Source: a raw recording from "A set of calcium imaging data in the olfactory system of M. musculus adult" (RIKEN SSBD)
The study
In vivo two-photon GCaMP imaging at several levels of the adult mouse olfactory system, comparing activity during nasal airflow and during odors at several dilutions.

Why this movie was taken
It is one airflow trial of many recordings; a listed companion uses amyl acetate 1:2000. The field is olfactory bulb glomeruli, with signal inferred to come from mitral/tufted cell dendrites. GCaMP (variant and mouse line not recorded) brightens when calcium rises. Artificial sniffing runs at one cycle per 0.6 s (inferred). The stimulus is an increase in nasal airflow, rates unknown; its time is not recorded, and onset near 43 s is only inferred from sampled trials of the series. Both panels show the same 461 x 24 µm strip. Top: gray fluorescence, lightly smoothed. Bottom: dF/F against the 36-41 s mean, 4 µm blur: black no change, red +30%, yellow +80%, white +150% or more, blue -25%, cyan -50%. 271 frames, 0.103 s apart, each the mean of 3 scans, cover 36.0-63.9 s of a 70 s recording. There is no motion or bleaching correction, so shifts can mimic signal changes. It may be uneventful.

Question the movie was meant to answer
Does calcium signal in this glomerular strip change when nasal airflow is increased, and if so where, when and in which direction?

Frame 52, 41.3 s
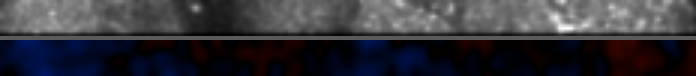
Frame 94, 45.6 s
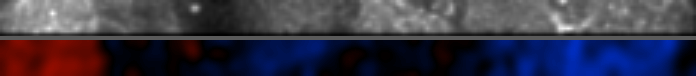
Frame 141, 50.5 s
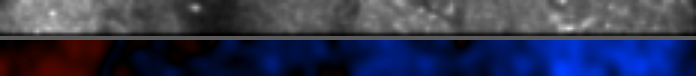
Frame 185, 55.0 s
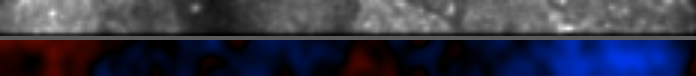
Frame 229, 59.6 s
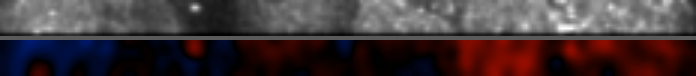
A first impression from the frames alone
Tonic suppression that builds for seconds during the airflow response. Calcium signal starts falling at about 44.0 s, within a few tenths of a second of excitation in the end glomerulus. It deepens until 51-53 s to about a fifth below baseline, ignores sniff phase, and mostly lifts over about two seconds after 56 s. A fall this deep implies substantial resting calcium, probably from ongoing activity that airflow removes. According to the notes, amyl acetate excites what appears to be the same tissue. If so, airflow quiets a glomerulus that odor can drive, which could raise odor contrast (speculative). Lost sensory input and lasting inhibition both fit.

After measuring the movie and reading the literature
Stronger nasal airflow quiets an odor-responsive glomerulus
In the single airflow trial available, one relay unit of a mouse's smell pathway, which an odor strongly excites, became about a fifth dimmer when airflow through the nose apparently rose, deepening over several seconds and recovering a few seconds after the response elsewhere ended.

Untested first: no second airflow trial, flow record, calcium-insensitive channel, filtered-air condition or blocker is available. The claim is about one glomerulus in one trial, and cause and mechanism are inferred.

A glomerulus that amyl acetate excites dims when nasal airflow apparently rises. All 33 of its tiles fall by more than 10%, against 6 of 21 in the adjoining glomerulus and 0 of 99 elsewhere. The fall starts at about 43.7 s, almost together with excitation of the end glomerulus, reaches 24% at 51-53 s, and recovers by half at 57.2 s and 90% at 59.2 s. All 16 one-sniff averages during it lie below all 11 before it, and the depth hardly depends on the baseline chosen.

A neighboring patch and the middle glomerulus stay level, lateral drift is about 0.1 µm, and the region's right edge is close to that of the odor response. Against this, the dimming begins farther left than the odor zone, and fine contrast drops 12%. In-plane blur of that size would leave the mean unchanged; a shift in depth or a local blood change is unlikely but not excluded.

The first reader is right on timing and depth. Amendments: two other glomeruli (G2, G4) dim by about 9%, faster, and G4 rebounds to 28% above baseline at offset. Of five glomerular regions, then, two brighten and three dim. 'Ignores sniff phase' fits only the deepest part. The odor link holds in 1 of 1 odor movies: over 100% up, then about 20% down.

Ongoing resting activity is an inference, supported by published basal glomerular activity (PMC13116878). Fast inhibition mirroring the end glomerulus fails, but slowly accumulating inhibition (8 s) fits, so I withdraw my earlier judgment against inhibition. Lost glutamate drive has a precedent for odors (PMC8059884). Background odor is weakened, not excluded: a dimming glomerulus (G2) also rises late in the odor trial. Odor contrast was not tested.

Nearest work opened: fast sniffing without odor hyperpolarizes 9 of 26 mitral/tufted cells (PMC6030445). Rat recordings under faster deodorized flow found no mean rate change (PMC3027679), so airflow does not generally quiet the bulb. What remains is a slow, whole-glomerulus example. A phase-sign pattern holds in 4 of 4 resolved glomeruli but was noticed afterwards and fails to resolve the glomerulus of interest. The probable source paper was not readable and probably plots this trial. Decisive next step: repeated filtered-air flow steps with glutamate and calcium imaged together.

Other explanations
1) Inhibition recruited by excited glomeruli (about 35%). G5 does not mirror G1 at once (r=+0.37 in 43.3-56 s), but a leaky integral of G1 with an 8 s time constant fits it (r=-0.86; -0.92 for all after 43.3 s). Shorter constants fit worse (4 s: -0.47; 2 s: -0.01). So fast mirroring is rejected, slow accumulating inhibition is not. Any slow curve would correlate, so this is weak support. Needs a GABA blocker.
2) Loss of excitatory drive from sensory neurons or external tufted cells (about 30%). Precedent: PMC8059884, odor suppression. Needs glutamate imaging.
3) Removal or dilution of a background odor (about 20%). For: this glomerulus is odor sensitive. Against, weakly: G2 and G4, not excited at odor onset (-0.04, +0.02), also dim in airflow. Yet G2 creeps up to +0.06 in the odor and +0.22 at odor end, so it is not odor-indifferent. Needs filtered air.
4) Axial focus shift or blood absorption (about 15%). Against: spared neighbors, and the sharp border with G4, which brightens at offset. For: fine contrast falls 12% in G5. It falls in dimming G2 and G4 too and not in G1, G3, M or br, which suits loss of active signal over constant background, but no calcium-insensitive channel tests it.
5) Bleaching: excluded by recovery.

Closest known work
Nearest opened: PMC6030445, fast sniffing without applied odor hyperpolarizes 9 of 26 and depolarizes 7 of 26 M/T cells, sign tied to sniff phase. Same: odor-free suppression of bulb output. Differs: awake, single cells, sniff rate. Left as new: whole-glomerulus calcium, apparent flow step at constant sniff rate, seconds-long deepening, in one glomerulus that an odor excites.
PMC3027679 (opened): rat M/T units under deodorized flow steps; no mean rate difference basal vs high, lower at low flow. That goes against a general quieting by airflow; per-cell values are in its Fig. S1, not seen.
PMC6306510 (opened): faster inhalation lowers spiking in some cells, raises it in others.
PMC6597857 (opened): phasic clean-air suppression in 21/231 superficial tufted and 2/89 mitral cells.
PMC8059884 (opened): suppressive M/T calcium nearly always with reduced glutamate, for odors.
PMC13116878 (opened): basal glomerular activity partly airflow-driven; nostril plugging lowers it; clean air left group ratios unchanged, which speaks against a strong background-odor effect in general.
PMC7378796 (opened): sniff locking background.

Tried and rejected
Lateral motion, saturation and bleaching. Baseline choice, in-plane blur and patchy dimming. Assumed detector offset makes the dip larger, -0.234 to -0.275. Two exponentials barely beat one for G5 (0.0747 vs 0.0821), so separate processes are not claimed. Immediate mirroring of G1 rejected, but my first statement that G1-driven inhibition is a poor fit is withdrawn (8 s integral). Phase-sign rule not resolved for G5 and br.
Processing: mean of 3 scans (0.103 s) is short against a 0.6 s sniff and a 12 s dip; 4 µm blur is absent from the gray traces; light smoothing and a 24 µm strip cannot make a dip confined to one region. The excerpt hides 0-36 s and 64-70 s. One plane, no projection. A last search was refused at the limit.

